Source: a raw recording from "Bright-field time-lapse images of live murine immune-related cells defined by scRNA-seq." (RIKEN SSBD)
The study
The depositors filmed single live mouse cells without labels, then isolated each with an automated cell picker and assigned its type by single-cell RNA sequencing. One set covers three cell lines (T cell, leukemia, hematopoietic progenitor); another covers primary CD4+ T, CD8+ T and B cells from blood.

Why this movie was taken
It is one of many recordings pairing a cell's appearance over time with its sequencing-defined type, and was not chosen for a particular event. This cell was assigned to the leukemia line; the lines were apparently imaged as a mixture (inferred from the file name). Greyscale transmitted light, Nikon Ti2-E inverted microscope, 20x objective, one focal plane; brightness is optical contrast and depends on focus, not a reporter. 30 frames, 1 min apart, 0 to 29 min. The field is 32 x 32 µm, enlarged 4x to 0.08 µm per pixel, with fixed contrast and no frames dropped or averaged. The crop appears re-centred on the cell in each frame, so travel across the dish cannot be read. No treatment, stimulus or control is recorded; medium, temperature and substrate are unknown.

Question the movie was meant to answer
What do the shape, outline and internal texture of this cell look like over 29 min, and do they change?

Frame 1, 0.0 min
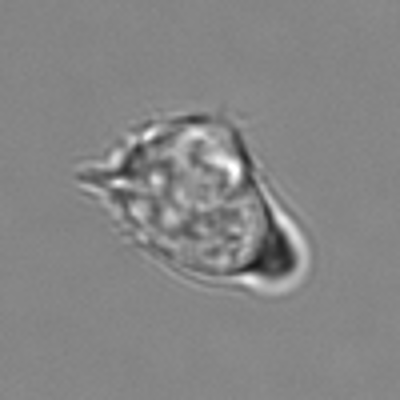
This is a single live mouse leukemia cell, identified by its transcriptome after filming. Cells of this kind carry a large nucleus in a thin layer of cytoplasm, and an actomyosin cortex under the membrane sets their outline. Uniform cortical tension keeps such a cell round; local actin polymerisation pushes out protrusions, while myosin contraction can squeeze cytoplasm forward or pull a rear in. With no stimulus recorded, the movie probes this spontaneous behaviour: whether the cell holds its shape or keeps remodelling it over 29 min.

At the start the cell is clearly polarised, about 19 µm from end to end. One end bears a smooth, rounded, uniform cap that lacks the granules filling the body, as expected where dense cortical actin or fresh bleb cytoplasm excludes organelles. The opposite end narrows to a pointed process, either a trailing tail or an adhesion to the substrate. Some cultured leukemia cells polarise without a stimulus into a leading edge and a rear uropod [PMC7010256], so the cap could be a front or a uropod; one frame cannot show direction. The body between is crowded with vesicle-like granules, and a bright curved structure lies near one flank, possibly a vacuole or nuclear fold; the nucleus has no certain boundary without a label. The continuous outline and absence of widespread blebbing suggest an intact cell.

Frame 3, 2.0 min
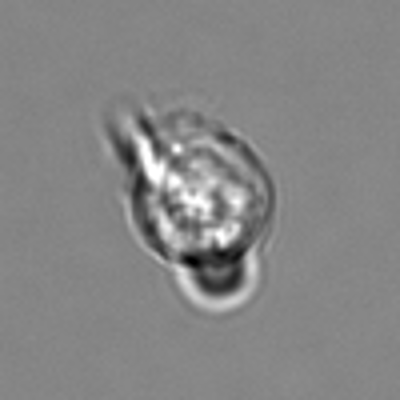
The cell remodels its cortex within a minute or two, first spreading and then contracting, while its cap holds its ground. At 1 min the body broadens to about 16 µm and puts out ragged, spiky projections, one tuft opposite the cap and another on the flank nearer to it, most likely ruffles or filopodia driven by local actin polymerisation. By 2 min most of these are gone and the body has rounded to about 11 µm across, with high-contrast, crowded contents. This fits myosin contraction and lost adhesion making the body thicker, though a focus change could add contrast. A blurred process remains opposite the cap, probably raised out of the focal plane; whether it is the original pointed tip or a folded ruffle is unclear.

The smooth cap survives all this and is now a knob with a constricted neck. Against the faint fixed pattern of the background it moves only about 1 µm while the body shifts about 4 µm, so the cap is probably held to the substrate. Blebs in other cells usually stop expanding within about 30 s and retract over 1-2 min [PMC4632591], so the cap is a poor fit to a simple bleb. An anchored, granule-free knob with the active edges elsewhere looks more like a uropod-like rear.

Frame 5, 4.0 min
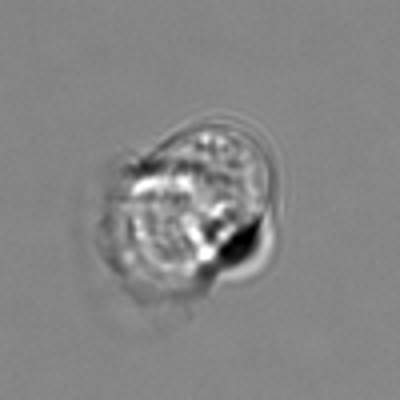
The cell keeps its cortex in motion and swings its body around the cap while pushing out lobes from its flanks. At 3 min a granule-containing bulge swells beside the cap, while spikes about 2-3 µm long, probably filopodia or retraction fibres, stand out opposite it. By 4 min the spikes are gone, and a broad, smooth-edged lobe borders the cap on its other side. Granules fill this lobe, so cytoplasm has flowed into it, probably squeezed by contraction elsewhere or drawn along behind a growing actin edge. Between these two frames the body moves about 5 µm toward the side of the first bulge, while the cap stays within about 1 µm of its place on the background. The cell therefore pivots on a nearly fixed point, perhaps pulled or pushed by the first bulge; its far side is now blurred and out of focus.

A rounded inner outline about 6-8 µm across, possibly the nucleus, is visible at 3 min, and a similar one lies away from the lobe at 4 min.

The cap persists but looks smaller and flatter, probably because the body now overlaps part of it. Its fixed position supports an attached, uropod-like rear, although the lobe beside it shows that nearby cortex can still protrude.

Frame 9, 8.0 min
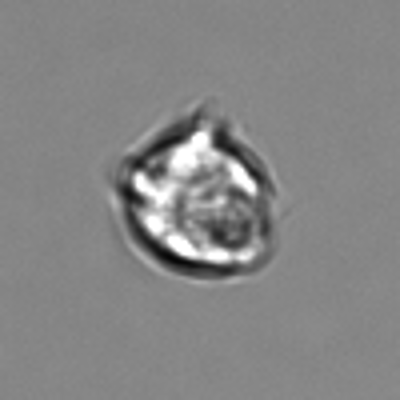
The cell keeps swapping one protrusion for another without settling on a front, then draws into a compact form. By 5 min the lobe of 4 min has shrunk to a small pointed tip, while a smooth, granule-filled lobe about 8 µm wide swells on the other side of the cap. That lobe is gone by 6 min, leaving an angular outline with a blurred fringe opposite the cap. Contraction in one region probably drives cytoplasm out where the cortex is weaker, until new actin and myosin pull the lobe back. The body moves by only about 1 µm a minute meanwhile, so this is remodelling nearly in place rather than crawling or rolling.

At 7 min the cell flattens on one side, showing a ring about 3 µm across, perhaps a vacuole. By 8 min it is about 13 µm wide with a strong rim, probably thicker, though focus may contribute.

The cap stays within about 1 µm of its place through 7 min. At 8 min it no longer projects, but a dark, rounded patch about 4-5 µm across lies inside the outline within about 2 µm of the same spot. The body has probably moved over the cap rather than absorbed it, so an anchored, uropod-like rear remains the best fit.

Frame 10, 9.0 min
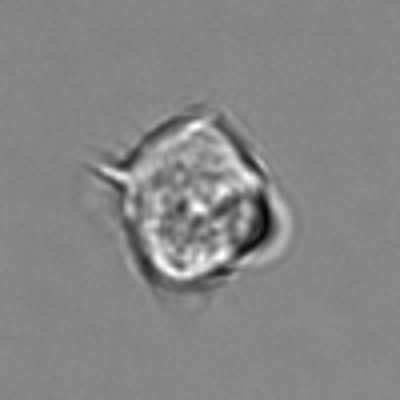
The cell leaves its compact state within a minute and appears to flatten again, so the rounding at 8 min was a pause in remodelling rather than a resting shape. The strong bright rim fades and fine granules become visible across most of the body, as expected if the cell thins; a focus shift could contribute. Nearly straight edges now run between corners, which suggests cortical tension pulling between a few anchored points, though no adhesions are visible.

From a corner that was only a small irregularity at 8 min, a thin spike about 3-4 µm long now extends, either a filopodium built on bundled actin or a retraction fibre left as the edge pulled in. The pointed process on the neighbouring side has shrunk to a blunt corner. Roughly opposite the spike, a smooth bulge projects again, with a dark inner edge and a pale outer border. It lies within about 1 µm of where the cap stood at 7 min and has the same optical character, so it is most likely the same cap uncovered as the body shifted, still at a different height from the body edge.

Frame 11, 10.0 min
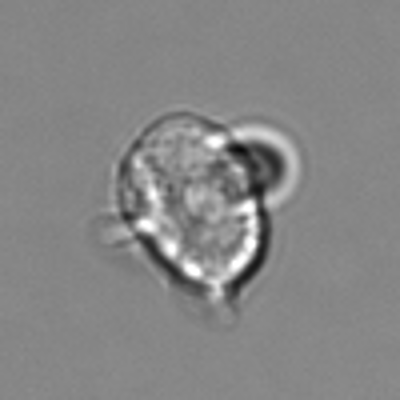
The cell pivots about its anchored knob and pulls its body past it, rounding out its angular sides. The body moves nearly 5 µm in this minute, while the knob stays within about 1 µm of its place on the background. The knob, about 5 µm across, free of granules and joined at a narrowed neck, is therefore probably the old cap exposed as the body swings clear, not a fresh outgrowth. Its broad pale border, bright where the rest of the cell edge is dark, shows that it sits at a different height from the body.

The knob and the spike of 9 min have both shifted about 40° around the body in the same direction, and a faint process between them about 15°. A cell turning about a fixed attachment would give such a shift, and the shortened, blurred stub is then the old spike.

Away from the knob, the body tapers to a short stalk with bright, beaded edges, perhaps a tether or retracting tail. The opposite dome is smooth and finely granular, so no single front is evident.

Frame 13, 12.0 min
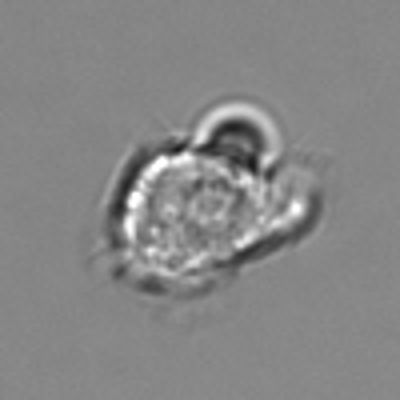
The cell goes through another round of spreading and contraction while still held at its knob. By 11 min it has flattened to about 16 µm long with a thin edge and granules in view throughout, and the stalk of 10 min has been absorbed. One end narrows to a creased tip, probably a tether or membrane fold. By 12 min the main body has rounded up again with a bright, beaded rim, probably thickened by cortical contraction. Beside the knob a new lobe extends, while a blurred skirt lies along the opposite margin, perhaps ruffled or retracting membrane.

The knob keeps its size and circular outline, and its place on the background to within about 1 µm. Its shift of about 35-40° around the body comes from the body moving about 3 µm past it. At 11 min a thin cell margin seems to cross the knob, so they overlap at different heights. Its unbroken position and its smooth junction with the cell earlier favour an attached part of the cell; a cell fragment or particle stuck to the dish, with the cell adhering to it, is still possible but less likely.

A ring about 3 µm across stays near the centre, possibly a nucleolus or vacuole.

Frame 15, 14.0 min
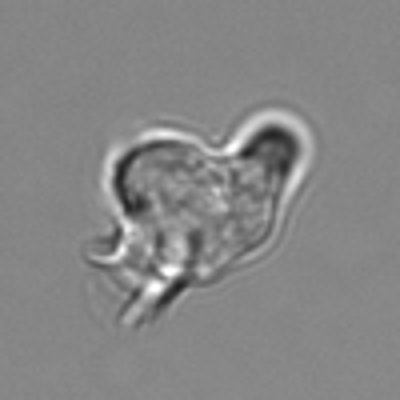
The cell spreads and stretches its body away from the still-anchored knob, ending polarised with two broad lobes at one end and a narrow tail at the other. By 13 min the bright rim of 12 min is gone, and the body has lengthened to about 18 µm. The lobe beside the knob has widened and filled with granules, so cytoplasm has flowed in past a shallow waist, probably squeezed by cortical contraction.

By 14 min a smooth dome bulges beside the knob, while the opposite end narrows into straight, parallel strands about 4-5 µm long and a hooked process. These are probably folded membrane or retraction fibres pulled taut as that margin draws in, though new protrusions are possible. Edge contrast around much of the body has reversed and now matches the knob's, so the body's height or focus changed and body and knob lie closer to one level.

The knob has stayed within about 1 µm of its place while the body moved about 4-5 µm away. Its neck has widened, and its border now runs smoothly into the cell's, as membrane drawn out from a fixed attachment would. This further weakens the attached-particle idea and favours a cell protrusion, though overlap could mimic continuity.

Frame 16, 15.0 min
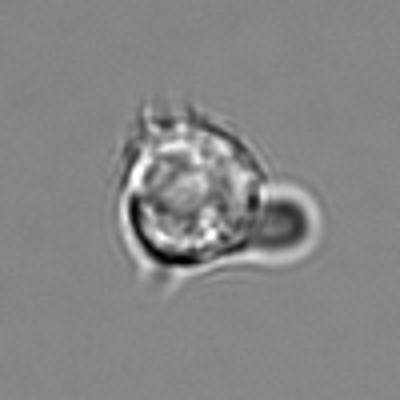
The cell breaks its long-held attachment and contracts from its spread, two-lobed form into a compact body about 11-12 µm across. Within this minute the body moves about 8 µm and drags the knob about 6 µm, after 14 min in which the knob had stayed within about 2 µm of one spot. Release of an adhesion followed by elastic and myosin-driven recoil is the likely cause. The broad dome has merged into the main body, and the inside now shows coarse, bright granules behind a strong rim on one side, which fits a thicker, contracted cell, though refocusing may add contrast. The granules surround a smoother region about 5 µm across with a paler centre, possibly the nucleus.

The long parallel strands are gone. Short spikes about 2 µm long stand on one margin and a blurred stub on another; either could be the remains of the tail, and the spikes could also be new filopodia.

The knob keeps its smooth, granule-free interior and is sharply necked on one side, while its other side runs into the cell outline. It now sits roughly 50° further around the body. Since it comes away with the cell, it is very probably part of it, though a firmly stuck particle is not excluded. Its survival argues against a short-lived bleb.

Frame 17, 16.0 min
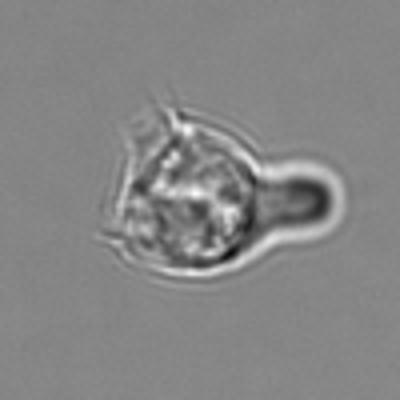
The cell stretches its knob into a smooth, finger-like protrusion and becomes polarised again, with spiky membrane at the opposite end. The knob lengthens from about 4-5 to 6-7 µm, and its neck is now nearly as wide as its tip. The body moves about 3 µm away while the tip moves only about 1 µm, so the finger is probably drawn out between an advancing body and a lagging tip. Both sides run smoothly into the cell outline, so an attached sphere now looks unlikely and a true cell protrusion is favoured. Granules stop at a curved boundary across its base: clear cytoplasm probably fills the stretched part while cortex or an actin-rich core holds organelles back, though tilt may have made the knob look shorter at 15 min.

Away from the knob, a thin, granule-free sheet spans the gap between pointed corners with spikes 2-3 µm long. Because the body is moving roughly toward this side, a spreading lamella fits better than membrane left behind, but retraction fibres at the corners remain possible.

The heavy rim has faded and the granules have rearranged around a bright central band, hiding the smooth region I suggested was nucleus; thinning, turning or refocusing could explain this.

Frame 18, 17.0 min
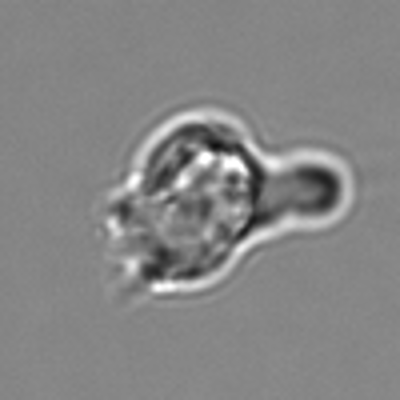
The cell holds its polarised form for another minute, drawing in the stretched side membrane so that its ragged margin now lies almost directly opposite the finger. The thin sheet and its clear spikes are gone. Part of that flank is now a smooth dome with a dark, granule-poor layer beneath its edge, while bright tufts and blurred short processes crowd the far end. Cortical contraction probably gathered the sheet into folds and pressed clear cytoplasm into the dome, but local actin growth could also have filled it; the tufts may be retraction fibres or ruffles.

The finger is about 6-7 µm long, so it has nearly stopped elongating. It remains broadly joined to the body, and a curved boundary still keeps granules out. Since 15 min the body has moved about 5 µm away from the finger while the tip has followed by only about 2 µm. A tip that lags behind an advancing body favours a uropod-like rear over a front.

Coarse bright granules now cluster towards the finger and dome, and a smoother central region, possibly the nucleus, is visible again.

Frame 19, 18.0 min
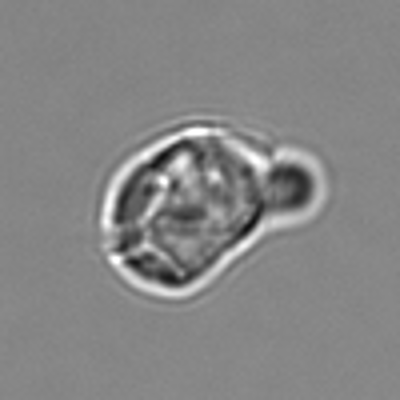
The cell draws its finger back into a short knob and swells at the opposite end, where the ragged margin of a minute ago becomes two smooth lobes. The finger shortens from about 7 to 4-5 µm; the rounded tip lasts, sharply notched on one side and still continuous with the body on the other. The tip moves only about 1 µm, and the body recoils about 1.5 µm toward it, so the base of the finger is probably taken back into the body rather than the tip pulled in. Tilt could account for some of the shortening.

The new lobes have a continuous rim, few granules, and bright, nearly straight lines separating them from the granular body; a small crease divides them. This resembles blebbing, in which clear cytoplasm lifts membrane off the cortex and the old cortex briefly holds organelles back. Contractile pressure may have moved fluid to the far end, but actin-driven spreading or unfolding of the gathered membrane fits too.

The coarse bright granules look less prominent, and a dark bar about 2-3 µm long crosses the body's centre, possibly a nucleolus or nuclear fold.

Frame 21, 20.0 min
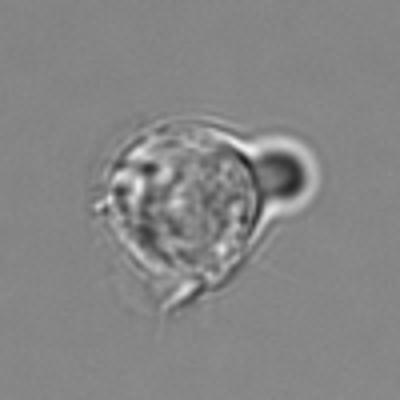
The cell fills its two far-end lobes with granular cytoplasm rather than pulling them back. By 19 min the bright lines that walled off the lobes are gone and granules reach almost to the margin, now creased and beaded, yet that margin stands within about 1 µm of where the lobes' outer edge was. The old cortex behind the lobes has probably broken down and let the contents flow up to the new edge, as happens when a bleb is consolidated into an advance; actin-driven lobes could fill in the same way.

By 20 min the body is nearly circular, about 12-13 µm across, with a thinner rim and coarse texture gathered away from the knob. A tapered process about 4 µm long now juts from the flank, near where faint fibres showed at 19 min, and a small tuft marks the far margin. They may be folded membrane or retraction fibres left by contraction, or new actin protrusions.

The knob stays about 4 µm long, broadly joined, with a curved boundary still excluding granules, and shifts by less than 2 µm. The dark central bar has gone, which weakens my nucleolus suggestion.

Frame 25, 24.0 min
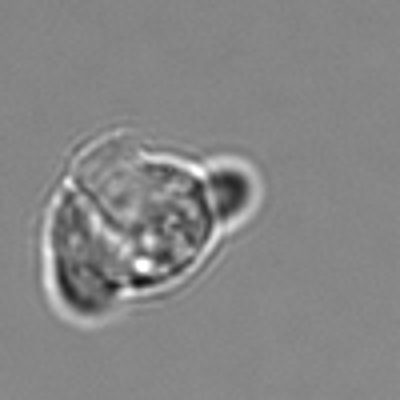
The cell advances away from its knob, stretches, and then releases it and moves on. At 21 min the far margin is ruffled and spiky, the knob stretches to about 6-7 µm and dark, granular material enters its base, so the granule boundary I described is not a permanent barrier; it stands out again at 22 min. At 22 min a bright refractile patch about 3 µm across appears in the far half and is gone a minute later, probably a transient fold or local thickening. Through 22 min the tip stays almost still on the background. By 23 min the body has pulled about 3-4 µm away and narrowed, the tip has followed by only about 1 µm, and the whole cell reaches about 23 µm, pinched to a point at the far end. A rounded, smoother region about 8 µm across in the far half may be the nucleus.

By 24 min the tip has jumped about 9 µm toward the body and the finger is a knob about 4 µm long, while the body itself has moved nearly 7 µm further the same way. A broad lobe and a thin, clear dome bulge on the leading side, separated by a straight crease that may be folded membrane or old cortex. Stretch against a held rear followed by its sudden release is how a uropod-like end would behave, probably driven by myosin; pressure from the same contraction may swell the leading lobes.

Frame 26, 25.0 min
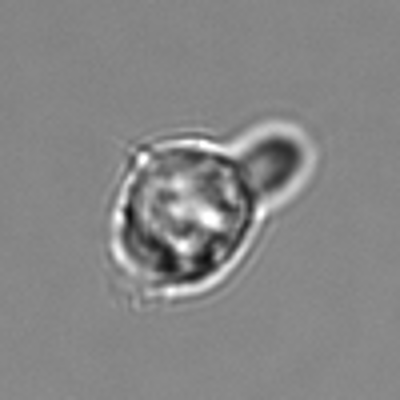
The cell keeps moving and its body advances into the ground its broad leading lobe had covered, rounding up to about 12-13 µm. The body moves another 5-6 µm away from the knob's side, making about 15 µm since 22 min, and the knob is drawn about 6 µm after it. The lobe is therefore overtaken and filled rather than withdrawn, and only the thin clear dome on the flank is pulled in or left behind. This fits bleb-assisted advance, in which a lobe inflates ahead and the body then flows into it as the rear lets go; an actin-driven lobe would look similar.

The knob lengthens again into a finger, from about 4 to 5-6 µm. It may be stretched as the body pulls on it, though clear cytoplasm squeezed in by the contracting body, or untilting, could contribute. The knob has again outlasted the lobes, so the two kinds of protrusion probably differ in cortex or anchorage.

A dark curved boundary still keeps coarse granules out of the finger. The straight crease is gone, so it was a transient fold or old cortex. A bright spot at a corner of the margin and a faint tuft nearby may be gathered membrane. The strong rim and coarse granules fit a thicker body, though focus may contribute.

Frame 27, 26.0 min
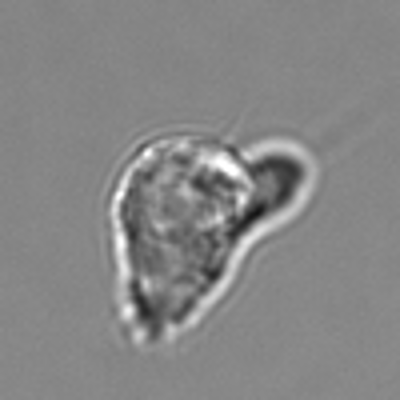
The cell leaves its rounded state by drawing out into a teardrop, lengthening its body from about 12-13 to 16-17 µm and tapering away from the finger to a blunt end about 4 µm wide. Granular cytoplasm fills most of the taper, so this is a stretch of the body rather than a clear bleb. Bright beads cap its tip near where the faint tuft lay at 25 min, perhaps an adhesion or folded membrane; actin-driven extension there would also fit.

The finger has stopped travelling, shifting by less than 1 µm. A thin, faint fibre now runs outward from near its tip for at least 6 µm, out of view, and points back toward the spot the knob left after 23 min. It is probably a retraction fibre or membrane tether left along the cell's path, which marks this end as the rear, although it was not visible at 25 min and could have come into focus only now.

The finger is about 5 µm long. Its base widens on one side into a smooth, concave edge running to the tapered end, as a cortex under tension would, while the other side stays notched. Granules form a wedge against its base but still do not enter. The coarse bright granules give way to finer texture, probably because the body thins, though focus may contribute.

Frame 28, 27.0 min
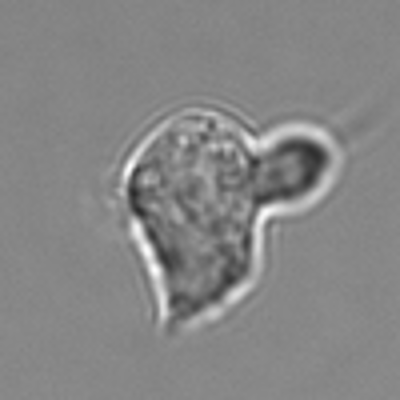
The cell stays stretched for a second minute between two nearly fixed ends, reaching about 17-18 µm in the body. The beaded blunt tip becomes a sharp point that lies within about 1-2 µm of the same place, and the knob moves less than 1 µm, so both ends are probably held to the substrate. The margin on the finger side fills out into a second, blunter corner with a nearly straight edge of about 7 µm between the two corners. Tension pulling the cortex between anchored points would give such edges, although local actin-driven spreading could have filled the second corner. The beads are gone, so they were probably short-lived folds.

The faint fibre still trails from near the knob's tip, in line with the earlier path, which supports a tether behind a rear. The finger lengthens slightly, from about 5 to 6 µm, and the concave edge joining it to the taper sharpens into a near right angle. Body and finger lengthen together, as expected if both are stretched or spread between attachments rather than exchanging cytoplasm. The fine, even granules support thinning, with focus a possible contributor.

The bright granular wedge at the base has dispersed and the boundary is fainter. Mottling inside the finger may be a little entering cytoplasm, but coarse granules remain outside.

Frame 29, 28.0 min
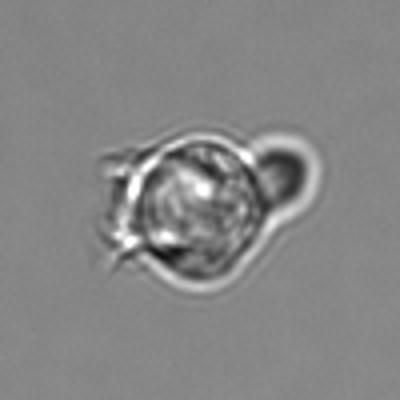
The cell lets go of its far attachment and recoils. Its body shortens from about 17-18 µm to a rounded form about 11-12 µm across, the tapered end with its pointed corners is gone, and the body's centre shifts about 3-4 µm back toward the knob. A strong rim and coarse bright and dark texture return, as expected if cortical myosin makes the cell thicker, though focus may contribute.

Opposite the finger, two bright tufts about 5-6 µm apart now flank a thin, faint margin, and a spike about 2 µm long juts from one of them. They could be the two corners of the taper gathered into folds and retraction fibres, if the cell also turned. They could instead have grown from the faint tuft already on that flank at 27 min, perhaps with new actin.

The finger shrinks to a knob about 4 µm long, and the knob itself slips about 2-3 µm back in the direction of the trailing fibre, which can no longer be seen. The shortening comes with the body recoiling toward the knob, so it reads as lost stretch rather than cytoplasm leaving the finger, although tilt could contribute. A dark curved boundary again marks its base, so the possible cytoplasmic entry at 27 min did not progress.

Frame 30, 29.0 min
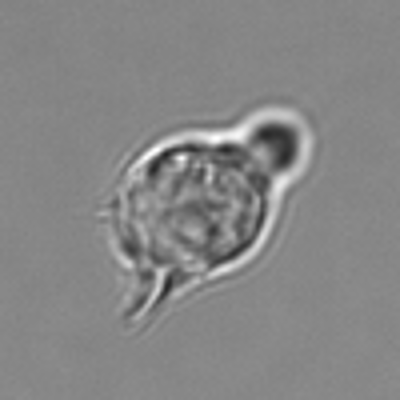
The cell relaxes from its contraction and becomes polarised again, spreading from about 11 to 12-13 µm and drawing out a forked tail about 5 µm long opposite the knob. The tail's straight, parallel edges suggest membrane pulled taut as a retraction fibre or folded rear, though new actin growth could also extend it. It probably comes from the tuft that carried the spike at 28 min, while a fine spike about 1 µm long remains of the other tuft. Its end reaches to within about 2 µm of where the taper was held at 26-27 min, so the cell may be reaching for, or still tied to, the same site. Both processes appear about 30° further around the cell and the knob about 15° the same way, so the cell partly turned.

The coarse bright granules give way to finer texture, which fits thinning or a focus change. The knob stays about 4 µm long and free of coarse granules, nearly fixed in place, but its neck now blends smoothly into the body on both sides.

The film ends without a settled shape: body, lobes and tails remodel within a minute or two, while the knob persists. The cell has nevertheless travelled about 26 µm overall, and its longest runs went away from the knob, so the knob is most likely a uropod-like rear, though its molecular identity is untested.

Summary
This leukemia cell keeps remodelling its outline around one lasting structure, a smooth, granule-free knob that behaves like an anchored rear. It starts polarised, about 19 µm long, with the knob as a cap at one end and a pointed process at the other (0 min). A faint fixed background pattern lets its position be followed despite re-centring. From 0 to 14 min the knob stays within about 2 µm of one spot, hidden under the body at 8 min, while the body spreads, rounds, swaps spikes and lobes and pivots around it. By 15 min the knob comes free and moves about 6 µm. It then stays nearly still until 23 min, as the body pulls away and stretches it into a finger (16-17 and 21-23 min). From 22 to 25 min the body travels about 15 µm away from the knob's side, and the knob follows in two jumps of about 9 and 6 µm. Far-side lobes at 18 and 24 min are filled or overtaken by the body within about a minute. A fine fibre trails from the knob at 26-27 min while the body is stretched; the cell recoils at 28 min and is polarised again at 29 min. Overall it travels about 26 µm.

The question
The movie answers this clearly for outline and partly for internal texture. The cell changes throughout and never settles: it is a tapered body with a cap at 0 min, rounded with a necked knob at 10 min, spiky with a long finger at 16 min, compact at 25 min, and tailed at 29 min. The body is granular; its texture alternates between coarse with a strong rim (8, 15, 25, 28 min) and finer (13, 26-27, 29 min). This often accompanies rounding and spreading, but the body's edge contrast reverses at 14 min while the knob's does not, so height and focus also change and one plane cannot separate them. The nucleus is never certain. One cell cannot show what is typical of the line; of three other leukemia-line recordings viewed, two show a similar knob and one is mostly round.

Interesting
1. The knob persists for the whole film while other protrusions last a minute or two, and it advances by sticking and releasing. I am fairly confident that it is a uropod-like rear: the longest runs go away from it, it lags and then jumps forward, and a fibre trails from it. In two other leukemia cells a similar knob also mostly trails. Round cells in the set drift too, so part of the travel could be passive, and early moves here have no consistent relation to the knob. Actin, myosin and ezrin or CD44 labelling, with adhesion imaging, would test this.

2. Coarse granules mostly stay out of the knob, with dark material entering its base at 21 min. A cortical barrier, dense actin or a narrow space could exclude them. Exclusion is moderately certain, its cause is not. Organelle and actin dyes in 3D would help.

3. Finger length follows the distance between the body and a lagging knob better than a simple exchange of cytoplasm between ends: finger and body lengthen together at 27 min and shorten together at 28 min. Contractile pressure may still inflate the leading lobes (18, 24 min). Confidence is moderate for stretch and low for pressure. Faster volumetric imaging with and without blebbistatin or a ROCK inhibitor, and local laser ablation of the cortex, would test it.

